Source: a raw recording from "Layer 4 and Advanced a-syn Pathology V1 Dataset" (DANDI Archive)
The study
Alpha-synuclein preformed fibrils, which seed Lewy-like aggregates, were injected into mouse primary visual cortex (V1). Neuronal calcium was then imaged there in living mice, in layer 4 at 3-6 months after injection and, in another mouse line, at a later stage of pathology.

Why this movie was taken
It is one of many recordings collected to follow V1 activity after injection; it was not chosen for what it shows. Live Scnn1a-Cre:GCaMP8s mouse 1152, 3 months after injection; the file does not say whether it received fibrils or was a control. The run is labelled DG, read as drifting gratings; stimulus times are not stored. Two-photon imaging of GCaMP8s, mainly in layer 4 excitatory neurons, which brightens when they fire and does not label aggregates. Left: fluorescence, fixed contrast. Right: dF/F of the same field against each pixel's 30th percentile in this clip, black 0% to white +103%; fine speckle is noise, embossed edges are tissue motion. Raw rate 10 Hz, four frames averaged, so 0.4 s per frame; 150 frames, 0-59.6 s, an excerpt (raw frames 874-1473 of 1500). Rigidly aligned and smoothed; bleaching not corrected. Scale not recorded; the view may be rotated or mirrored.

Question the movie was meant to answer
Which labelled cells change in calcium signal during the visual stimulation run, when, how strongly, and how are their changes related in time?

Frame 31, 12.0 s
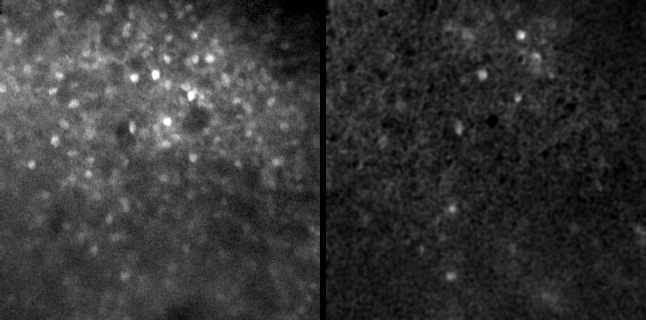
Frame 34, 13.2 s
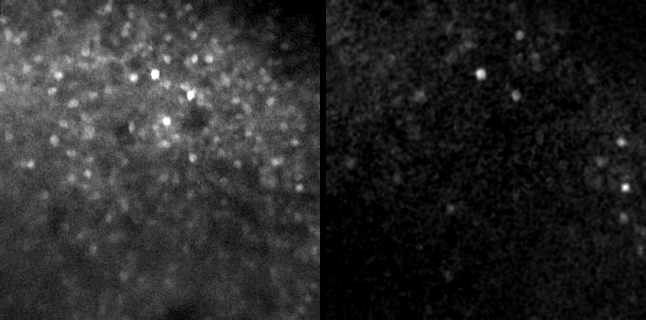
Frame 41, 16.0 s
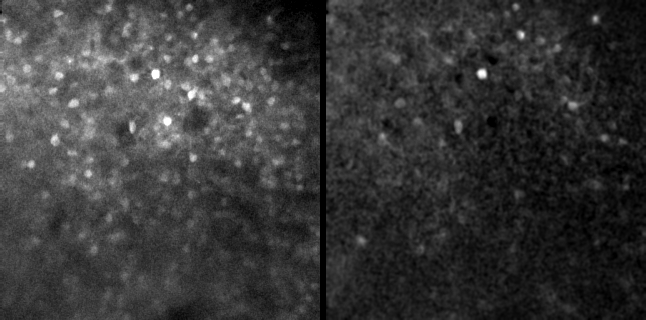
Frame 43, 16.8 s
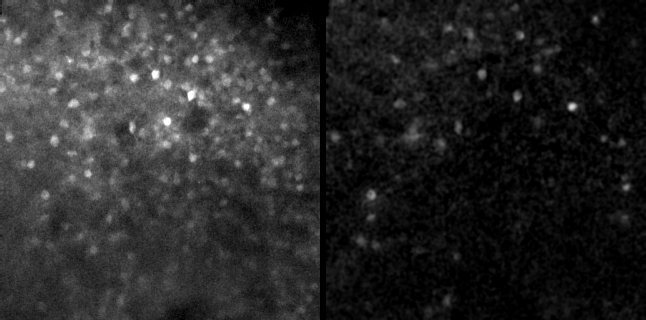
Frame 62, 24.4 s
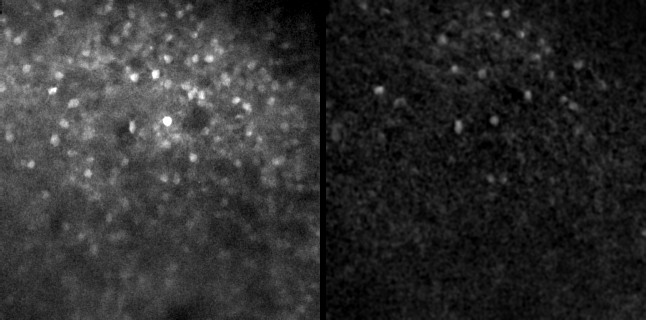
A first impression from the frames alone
The same four-neuron combination returns about 32 s later. Comparing positions across contact sheets, the cells the notes call 'upper-middle neuron' and 'rightmost cell above the smaller gap' appear to be one neuron. The other three positions also match between epochs. All four are active together at 16.8 s and again at 48.4-48.8 s, after some joint activity from about 12 s and 44.8 s respectively. In the sampled frames from 25.6 to 35.6 s none is clearly active. The right-edge cell is the sharpest marker: it rises near 12.4 and 16.4 s, then near 44.8 and 48.4 s. That is a lag of about 32 s, close to eight of the roughly 3.95 s cycles in the notes. Grating sets often use eight directions, so one stimulus sequence may have repeated. Alternatively this is a spontaneously reactivated ensemble. Onsets are not identical: the upper-middle cell starts about 26 s apart, and the bright soma is silent the first time and at the ceiling the second.

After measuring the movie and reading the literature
Four V1 cells co-active twice, without shared timing
Four brain cells in a mouse's visual cortex really are bright together twice in one minute, about half a minute apart, but they do not keep a common 32-second timing, and whether the overlap is more than coincidence depends on how activity is counted.

What cannot be tested comes first: there is no stimulus log and only 600 of the 1500 raw frames, so at a 32 s lag the clip allows a single repeat. Neither the stimulus nor the ensemble cause can be decided.

What is seen: all four cells are the same neurons in both epochs (4 of 4, footprint r 0.91-0.98) and are active together at 12.4-18.0 s and 46.8-48.8 s. The bright soma is silent in the first and at ceiling in the second. The gap is not wholly quiet, because the right-edge cell has a weaker event at 25-28 s.

What is not seen is the common period. One of four cells has its best self-lag at 32 s; the others lie at 27.6, 34.8 and 36.4 s. Recruitment order changes and the right-edge cell's active neighbours differ between epochs. The right-edge cell alone supplies the 32 s figure, and part of its signal is shared with its surround (r=0.55).

Is the overlap coincidence? I first thought so, and a further check weakened that. With the middle threshold it is at chance at every neuropil setting (p 0.07-0.28); with a laxer or stricter one it exceeds chance (p 0.008 or lower). The windows were picked to fit these cells, which flatters the result. When windows are searched freely, the best set is seven cells at a 29.6 s lag, including all four, and shifted data do as well in 7-12% of draws. Recurring sets beyond the null appear in 3 of 5 other movies, with lags from 27.2 to 38.4 s, and one of those is the spontaneous run. So loosely recurring co-activity may be real in this dataset, but it has no 32 s clock and does not require gratings.

A repeated stimulus sequence keeps some support: field recurrence peaks at 30.4 s (p 0.062; 0.032 without the four) and eight-trial repetition shows at some trial phases. Against it, 4.0 s trials show nothing, no other grating run confirms it, and the spontaneous run has a similar peak at 35.2 s.

Could processing have made it? Averaging four raw frames limits onset timing to 0.4 s but cannot create events lasting seconds; the percentile baseline affects scale; motion and focus are excluded. Excerpting limits the evidence to one repeat.

The nearest paper opened, PMC8376248, already shows recurring V1 ensembles, spontaneous and evoked, in layer 2/3. What remains new is slight. The full run with the stimulus log would settle it.

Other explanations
1. Fixed eight-stimulus sequence repeated, about 12%. For: field recurrence peaks at 30.4 s (familywise p 0.062; without the four cells 0.032); at 3.95 s trials lag 8 has nominal p under 0.002 at one of six phases and 0.022 at another. Against: not corrected for phase or period; p=0.325 at 4.0 s trials; 31.6-32 s itself gives z 2.0 and 1.5; 0 of 4 other grating runs confirm it; the spontaneous run peaks at 35.2 s (p 0.046). Decisive test, the stimulus log, is missing.
2. Same or similar grating in random order, about 8% for the group. For: right-edge rises at 12.4, 16.4, 44.4, 48.4 s fit a 4 s beat. Against: the other three cells do not share those times. Beat evidence: 0.25 Hz is a leading field frequency in the main movie and 2 of 4 other grating runs, not in the spontaneous run; in main-movie onsets the 4.0 s power is weak (0.06; best 3.9 s, 0.10), and 0.02 and 0.06 in the remaining two runs.
3. Ensemble proper, included in the 45%. Against: partner cells change between epochs ((296,141) then (298,168)) and order is not kept.
4. Motion or focus, under 3%. Local neuropil contributes to the right-edge cell.
5. Misidentified cells: rejected.

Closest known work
Nearest: PMC8376248 (opened in passages), layer 2/3 V1 ensembles in spontaneous and grating-evoked activity, tested against shuffles and lasting weeks. Same: V1 cells repeatedly co-active with and without gratings. Differs: many repeats, formal detection, layer 2/3. Left as new here: only that it is layer 4 and one repeat in one clip, not established as more than coincidence.
PMC11015011 (opened in passages): V1 ensembles to eight directions in random order, with a stimulus log; layer 2/3.
PMC7092962 (opened in passages): about 90% of layer 4 cells respond to gratings; no test of repeated groups.
PMC8643497 (opened in passages): striatal fibril seeding raises S1 layer 2/3 reactivity and whisking-related correlations; no recurrence timing.

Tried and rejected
My first reading, that the overlap is simply chance, rested on one threshold; a check shows it fails at two of three thresholds, so it is withdrawn as a firm claim. I had also counted the 7-cell set as a different, larger set; it contains the four cells. Population-vector similarity against circular shifts: rejected, dominated by autocorrelation and the 4 s beat. Trial-lag test at 4.0 s: no lag-8 excess; at 3.95 s: excess at two of six phases, uncorrected, and its planted control was uninformative because the unplanted data already passed. Same-cell recurrence with shuffled 4 s blocks: kept; planted repeats give z about 3 at 20% of cells and 5-6.6 at 50%, but 5-10% would be missed. Left-panel trace of the bright soma: clipped, so the right panel was used.

